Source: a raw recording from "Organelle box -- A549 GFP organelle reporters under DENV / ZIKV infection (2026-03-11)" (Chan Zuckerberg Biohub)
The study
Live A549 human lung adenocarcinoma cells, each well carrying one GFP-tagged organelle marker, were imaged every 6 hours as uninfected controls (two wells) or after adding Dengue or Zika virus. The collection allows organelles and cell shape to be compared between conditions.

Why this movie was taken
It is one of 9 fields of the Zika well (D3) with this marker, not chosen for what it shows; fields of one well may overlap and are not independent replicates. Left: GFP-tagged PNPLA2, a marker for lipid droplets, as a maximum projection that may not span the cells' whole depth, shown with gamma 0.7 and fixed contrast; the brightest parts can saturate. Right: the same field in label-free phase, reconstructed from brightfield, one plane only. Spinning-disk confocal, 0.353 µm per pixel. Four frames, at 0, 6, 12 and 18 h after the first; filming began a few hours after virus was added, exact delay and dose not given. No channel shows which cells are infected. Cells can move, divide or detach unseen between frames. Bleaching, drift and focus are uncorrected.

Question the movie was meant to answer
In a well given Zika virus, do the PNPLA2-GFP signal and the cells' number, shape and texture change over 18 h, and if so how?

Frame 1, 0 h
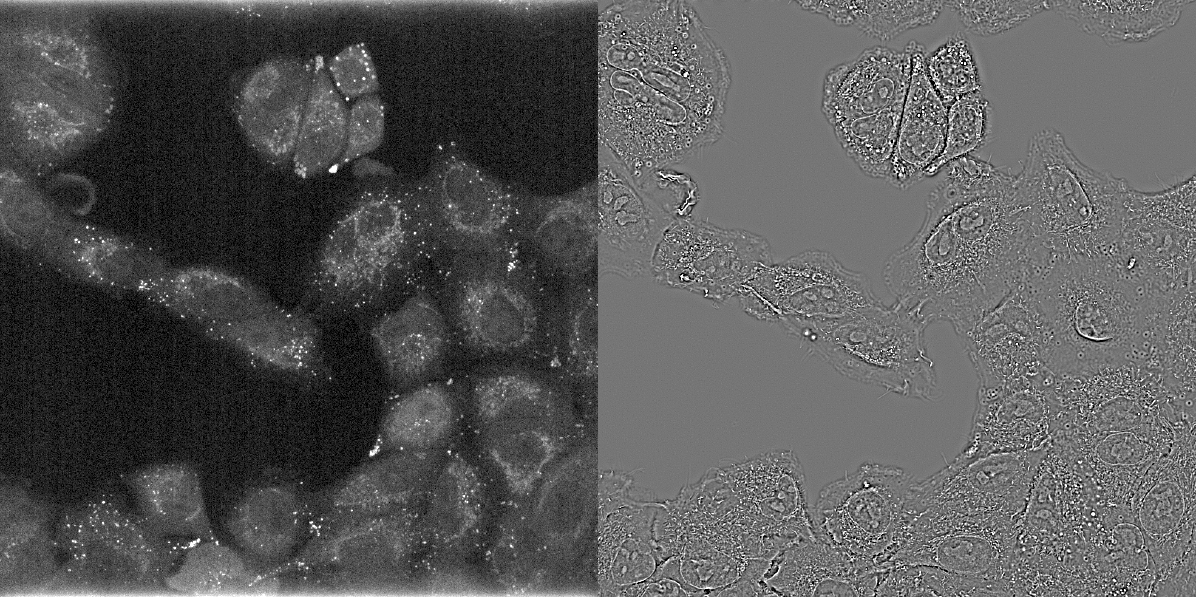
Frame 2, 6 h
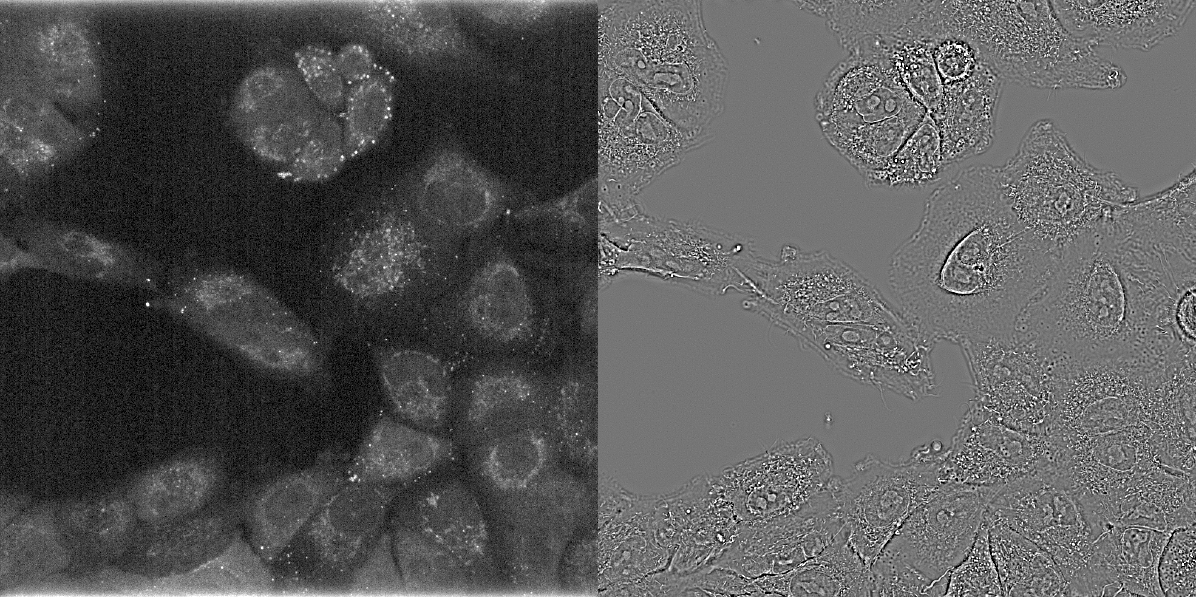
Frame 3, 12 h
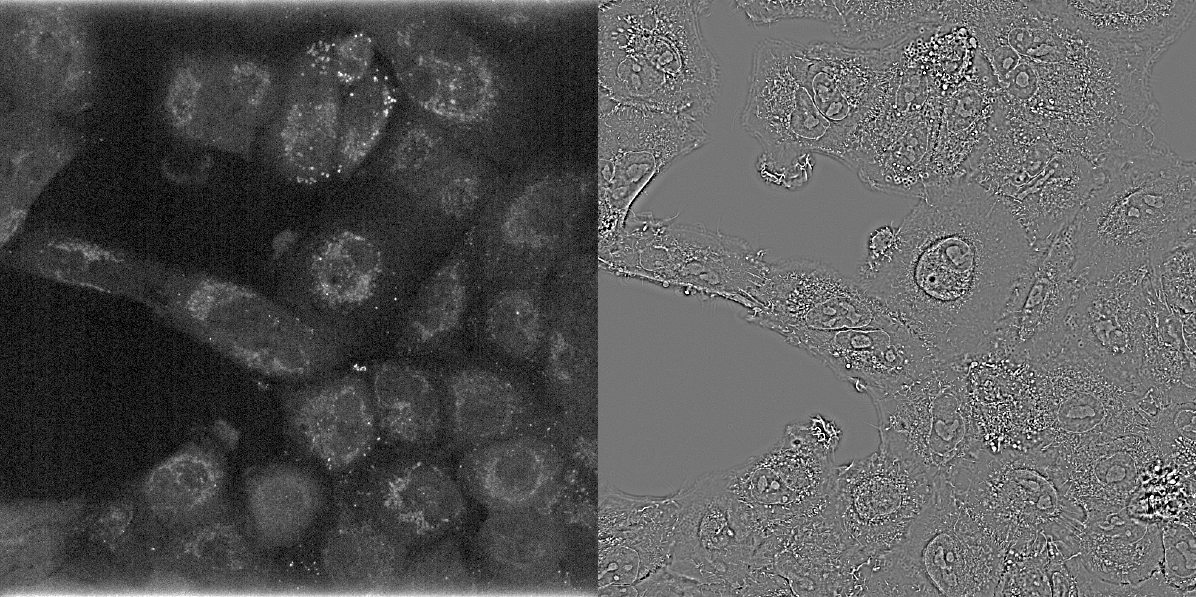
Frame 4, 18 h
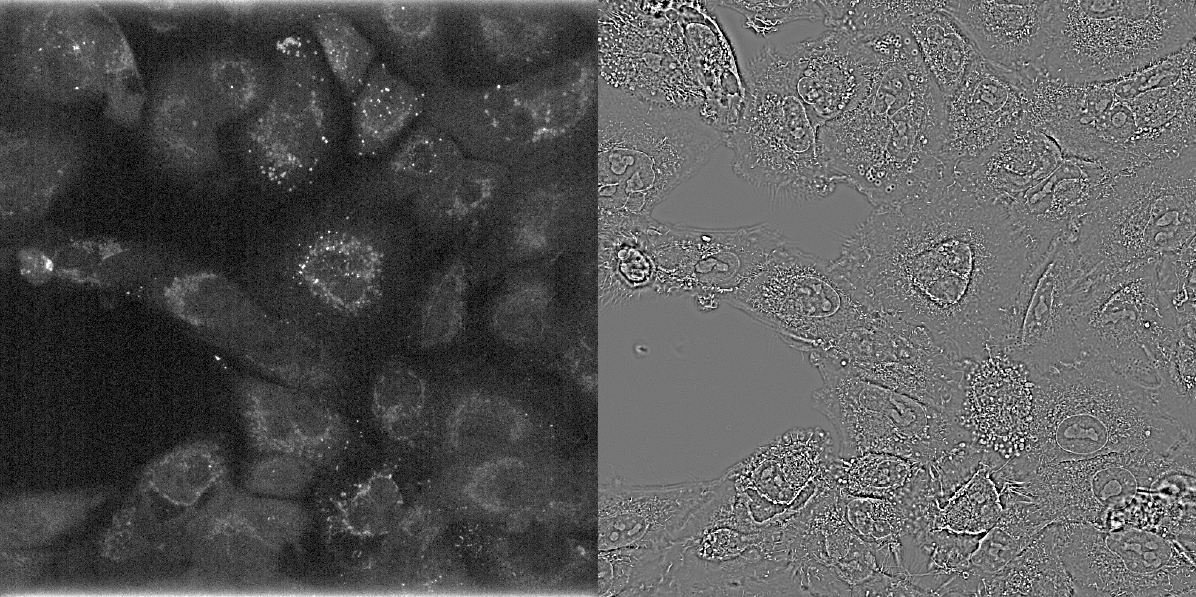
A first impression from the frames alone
PNPLA2 goes from scattered puncta and network, to a granular cap, to a perinuclear ring, to a ring studded with bright spots. Seen: at 0 h the cell holds puncta across its cytoplasm and a network around its nuclei. At 6 h a fine granular patch lies over the nuclei and peripheral puncta are few. At 12 h the signal is a coarse ring, and at 18 h the ring carries many more bright spots. The phase image shows a raised, dark-edged centre from 6 h. Known: PNPLA2 can reach droplets through the ER, and Zika remodels perinuclear ER. Inference: the lipase may leave peripheral droplets, collect in a perinuclear compartment, then load onto droplets forming or gathering there. Having two nuclei, or a change in cell height, could produce the same pattern. The brightening of spots late on is hard to explain by bleaching.

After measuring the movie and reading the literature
Lipase spots shift and recover in one cell
In one two-nucleus lung cancer cell from a Zika-treated well, bright spots of a fat-digesting enzyme fell to less than a third over 12 hours, mostly vanishing from the cell's edge, then doubled around the nuclei by 18 hours; a similar fall and recovery appeared near the nucleus in 2 of 5 uninfected cells, while the lasting loss at the edge appeared in none, so neither a virus effect nor its absence is shown.

First, what could not be tested: infection of this cell, droplet identity by lipid dye, an ER marker, the z-stack and Dengue wells. Cause and mechanism are therefore open.

PNPLA2 (ATGL) is the lipase that starts fat breakdown on lipid droplets, and it is found on ER when its delivery is blocked. The first reader saw its layout change in one two-nucleus cell.

The observation holds in that one cell. It stays in place and is identifiable throughout. Bright spots fall from 77 to 22 over 12 h and rise to 46 at 18 h, robust to moving the circle. The far-from-centre share drops from 50 to 15% and stays low at 20%. The profile becomes a ring. At 18 h the spots lie on phase-bright granules; at 6 and 12 h that match is not significant.

To ask whether this is special, I followed 5 uninfected cells and 2 other Zika-well cells by hand. Within 55 px, 2 of 5 uninfected cells fell to a third or less and then at least doubled; neither other Zika cell did. So fall and recovery near the nucleus need no virus. With a 75 px circle the two are less clear, and their identity at 18 h is less certain than the target's. The one uninfected two-nucleus cell formed a cap at 18 h but ended with fewer spots. Lasting outer loss was in 0 of 5 uninfected and 0 of 2 other Zika cells. The whole sequence was in none of the seven. The target thus remains unmatched as a whole, and rests on one cell.

The early loss has wider context. Bright spots per cell area fell by half or more from 0 to 6 h in 3 of 3 Zika fields, and fell less in 2 of 3 uninfected fields and not in the third. All Zika fields are one well, so virus, medium and handling cannot be separated.

A maximum projection could itself produce cap and ring as the cell rises or flattens, and may have missed depth. It does not readily explain spots doubling on phase granules. Four frames, 6 h apart, cannot tell movement from loss and new formation.

The nearest paper opened (PMC10754076) shows ER, not PNPLA2, gathering beside the nucleus in Zika-infected cells. My searches found no report of PNPLA2 relocation in Zika infection. I put ordinary droplet turnover and repositioning at 60%, a virus-driven lipase shift at about 12%, and the full strip-and-reload reading at 7%. A lipid dye, infection stain and z-stacks across several wells would decide.

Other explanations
1. Cell height or projection alone, about 15%. For: raised dark phase edge; a cap over nuclei is what a maximum projection of a tall cell gives; the projection may miss depth. Against: spot share doubles from 12 to 18 h and the 18 h spots match phase granules. Cannot be tested without the z-stack. 
2. Zika-driven ER concentration, then PNPLA2 loading on perinuclear droplets, about 12%. For: virus was added; lasting outer loss in 0 of 5 uninfected cells; Zika concentrates ER near the nucleus from about 16 h (PMC10754076). Against: fall and recovery in 2 of 5 uninfected and 0 of 2 other Zika cells; infection of this cell unknown, no ER marker. 
3. Bleaching or well-wide handling alone, about 8%. For: the first drop is in 3 of 3 Zika fields. Also, uninfected fields drop in 2 of 3 (20.7 to 13.0; 23.1 to 18.3; the third 13.6 to 14.8). Against: the late recovery. All Zika fields are one well, so handling and virus cannot be separated. 
4. Two nuclei as the cause, about 5%. A cap occurs in both two-nucleus cells examined, target and 1 uninfected; the recovery is also in uninfected cells not selected for two nuclei.

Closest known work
Nearest opened: PMC10754076. Zika-infected cells with an ER marker, live in HeLa: ER clusters converge beside the nucleus, rising from 16 h. Same: inward shift over hours. Differs: ER marker, confirmed infection, no PNPLA2 in passages read. Left as new: PNPLA2 layout followed in one cell of a Zika-treated well, infection unknown. 
PMC7708840 (opened): Zika makes dense tubular matrices in central ER; ER reporter, U87 cells. 
PMC13288479 (opened): in A549 cells, Zika and West Nile replication vesicles cluster on one side of the nucleus; same cell type, but fixed staining and not a droplet ring. 
PMC3138737 (opened): ATGL (PNPLA2) needs COPI machinery to reach droplets and stays on ER when blocked; no virus. 
PMC8122965 (opened): droplet speed and displacement rise after Zika in astrocytes; lipid dye, not PNPLA2. 
PMC4446796 (abstract only): droplets disperse from the centre in starvation, without virus. 
PMC13737787 (abstract only): a duck flavivirus suppresses ATGL and droplets accumulate; level, not position.

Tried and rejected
Automatic nearest-patch counts as a null for doubling: patches are not reliably the same cell, and none of the main-field patches doubled although the target did. For the record they gave gains of at least 10 with doubling in 2 of 17 Zika_3/Zika_8 pairs and 1 of 33 uninfected pairs, so automatic counts did not show the late gain to be common. Replaced by hand tracking of 8 cells, chosen for being followable, not at random. Whole-field counts replaced by counts per cell area. Gain or noise change rejected. Saturation is minor: 63-330 pixels per field.

